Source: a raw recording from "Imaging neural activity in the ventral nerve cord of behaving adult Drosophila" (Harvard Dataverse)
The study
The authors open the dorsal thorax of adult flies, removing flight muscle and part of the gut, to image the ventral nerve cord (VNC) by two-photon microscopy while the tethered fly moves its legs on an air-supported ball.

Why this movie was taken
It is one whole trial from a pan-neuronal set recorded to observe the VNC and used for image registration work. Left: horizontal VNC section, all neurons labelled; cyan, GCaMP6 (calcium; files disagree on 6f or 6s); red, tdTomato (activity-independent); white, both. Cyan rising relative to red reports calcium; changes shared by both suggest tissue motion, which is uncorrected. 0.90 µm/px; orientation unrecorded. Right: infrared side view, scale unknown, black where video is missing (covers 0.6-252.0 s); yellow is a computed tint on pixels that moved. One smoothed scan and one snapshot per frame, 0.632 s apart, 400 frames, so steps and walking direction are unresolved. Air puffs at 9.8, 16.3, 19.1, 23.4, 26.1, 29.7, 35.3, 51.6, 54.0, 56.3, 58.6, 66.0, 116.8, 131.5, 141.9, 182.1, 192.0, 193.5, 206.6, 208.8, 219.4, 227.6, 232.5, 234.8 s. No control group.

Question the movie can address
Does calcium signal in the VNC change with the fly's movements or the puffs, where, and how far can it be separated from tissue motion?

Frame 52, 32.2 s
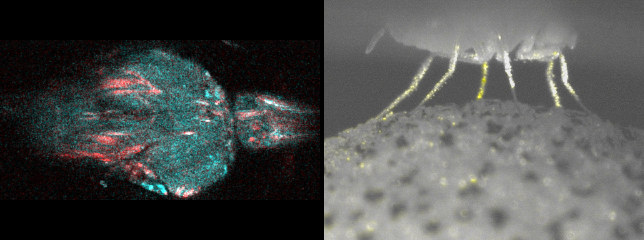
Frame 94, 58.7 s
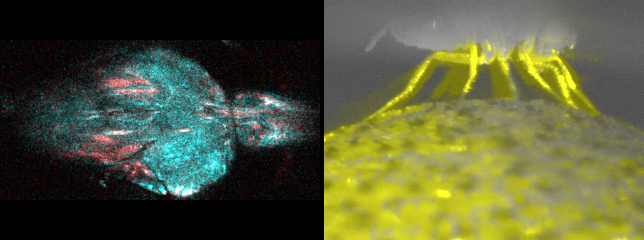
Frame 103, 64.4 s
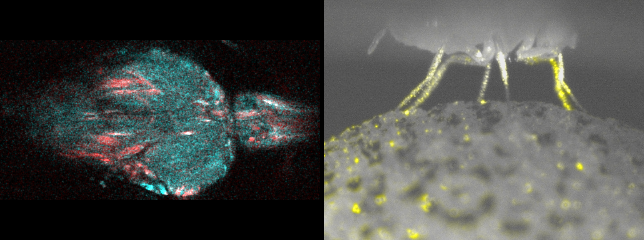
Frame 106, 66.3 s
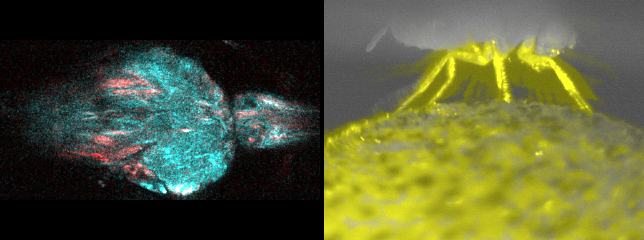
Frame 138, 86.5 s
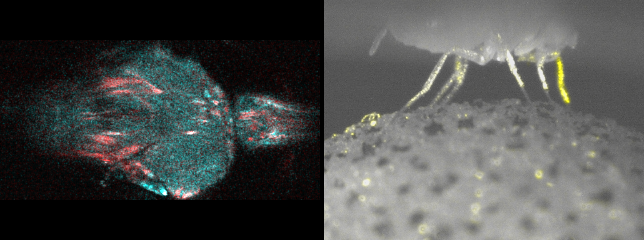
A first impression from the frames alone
Puffs without a long bout recruit a brief, midline-weighted pattern distinct from the bout pattern. Seen and measured in the notes: at 10.7, 35.4, 207.3, 227.6 and 232.4 s GCaMP6 rises along the midline and in both halves for about one or two samples, often least in the half that dominates bouts. At the puff of 182.1 s the early rise is nearly gone at 182.5 s, before the bout develops at 183.8 s, so the two components separate in time within one trial. Inference: the early part may be ascending or intersegmental mechanosensory and startle circuitry, and the later part leg premotor and motor activity with feedback. Every such puff also jolted the legs or ball, so reflex and limb feedback remain possible.

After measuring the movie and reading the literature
Air puffs briefly raise midline nerve-cord calcium
In one fly, all 24 air puffs were followed by more calcium along the midline of the nerve cord than leg movement predicted, but the second fly showed this only weakly, the third was uninformative, and the cells and the cause are unknown.

The needed test, puffs without movement in several flies, cannot be run here, and the pattern does not clearly repeat in the 2 other movies. What remains is a consistent effect in one fly.

There, spontaneous bouts raise calcium mainly in the lateral leg neuropil. Puffs add a short rise in a midline strip with side bars, and a smaller rise in the neck connective, for about three scans. I predicted the midline from both lateral halves, neighbouring scans and leg motion, trained only on other stretches of the movie. All 24 puffs exceed the prediction by more than 0.10 dF/F, and 18 exceed the largest of 19 off-puff motion increases (mean 0.214 vs 0.037). Nonlinear models keep the difference but leave 11-14 of 24 above that maximum. Over three scans, midline relative to lateral signal is 0.53 or more at every puff and 0.46 or less at the three comparison onsets.

The wording needs narrowing. Midline exceeds both halves in 8 of 24 puffs; the rest is an excess over the bout pattern, not dominance. It is equally large whether or not movement follows (0.21 vs 0.23, p=0.51). The bout-dominant half is least in 3 of the 5 named frames. At 182.1 s, a puff-like pattern fades, returns and then gives way to a bout-like one, one event that supports the sequence.

Could processing have made it? The section is a single plane, scanned row by row and smoothed, so single onset frames mislead. Row re-timing in either direction and averaging over scans preserve the effect. tdTomato stays nearly flat, though only rigid registration was used. Averaged maps are not the only support, since the count is per puff.

In a second fly with 14 puffs, puff and self-onset maps look alike (p=0.75); a post hoc test finds a small surplus (p=0.013). A third has three puffs. Slower scans and indicator, and unknown depth, may hide it.

The cause is inference. External mechanosensory drive fits medial, fast targets of vibration-sensing neurons and puff-responsive ascending neurons with medial arbors that do not encode backward walking, the nearest known result. A puff-specific reflex or descending wind signal remains possible. What is left as new is a population map in one fly. The source uses puffs to elicit walking and, in the text read, plots no puff map.

Next: puffs with legs immobilised and off the ball, antennal or leg mechanosensors silenced in turn, in several flies at recorded depth.

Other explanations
1. A puff-specific reflex or startle movement (bracing, abdomen) with its own motor, ascending or feedback activity, about 28%. For: legs or ball moved at every puff and snapshots do not resolve the movement. Against: residual not related to motion amount (rho 0.03). Needs immobilised legs; cannot be run here.
2. Raster timing, GCaMP kinetics, or a nonlinear movement relation, about 7%. For: rows seem to be scanned top to bottom, so f140, f153 and f232 may look midline-poor partly because the midline row was scanned before onset; flexible models reduce the separation to 11-14 of 24 above the off-puff maximum. Against: row re-timing in both directions and 2-3 scan averages keep the effect.
3. Tissue motion or focus, about 4%. Against: midline tdTomato -0.03 to +0.05 at puffs; all but three puff tdTomato residuals have |z|<=2.1, those three are +2.3 to +2.4. Registration was rigid only, so small focus shifts are not excluded.
4. Light or electrical artefact, about 1%; no matching background rise.
Descending wind or arousal versus local sensory input is not separable and sits inside the best explanation.

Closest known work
Nearest: PMC10076225 (opened). Puff-responsive ascending neurons (SS36112) respond to CO2 and air puffs, do not encode backward walking, and project medially in T1-T3. Same: puff-locked, distinct from walking, medial cord, connective. Differs: labelled axons in the connective. Left as new: only a population map, in one fly, of a midline puff excess beside a lateral bout pattern.
PMC8665017 (opened): targets of vibration-sensing club axons lie in medial mVAC and are faster than lateral claw targets; optogenetic and controlled tibia stimuli, no puffs in passages read.
PMC12048489 (opened): club pathway exteroceptive by connectome; wind detection suggested, not measured in passages read.
PMC7752136 (opened): 10B-alpha encodes tibia vibration, some ascend; no puff in passages read.
PMC9411199 (opened): pan-neuronal cord recordings; the passages returned showed no puff or midline neuropil result.
PMC8445324 (not opened; search abstract): female response to substrate vibration through leg neurons.

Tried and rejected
Script error. First dF/F maps had a biased denominator with false negative edges, replaced. The two-minus-three-frame index had 2 self onsets (p=0.013), too few to rely on. Other-movie lagged test was affected by slow GCaMP6s decay, so the increment test is post hoc. First-pass residuals were in-sample; repeated with blocked cross-validation, nonlinear models and row re-timing, which kept the group difference but increased overlap. Went against the reading: with-bout and without-bout puffs equal (p=0.51); midline above both halves in only 8 of 24; other2 maps alike (p=0.75); one off-puff event (f217, in-sample 0.16) reached puff-like size; weakest puff responses were 16.3 s and 234.8 s (residual 0.10-0.11, z<3). Decline with puff order is not significant (rho -0.36, p=0.08). Averages in a check show residual 0.05 before puffs from earlier nearby puffs; 10 isolated puffs show none (-0.01 to 0.00), then 0.11-0.14. Lower-half clipping reaches 17% of ROI pixels in the brightest frame. Literature on suppression of self-caused input: no direct match, last search refused.

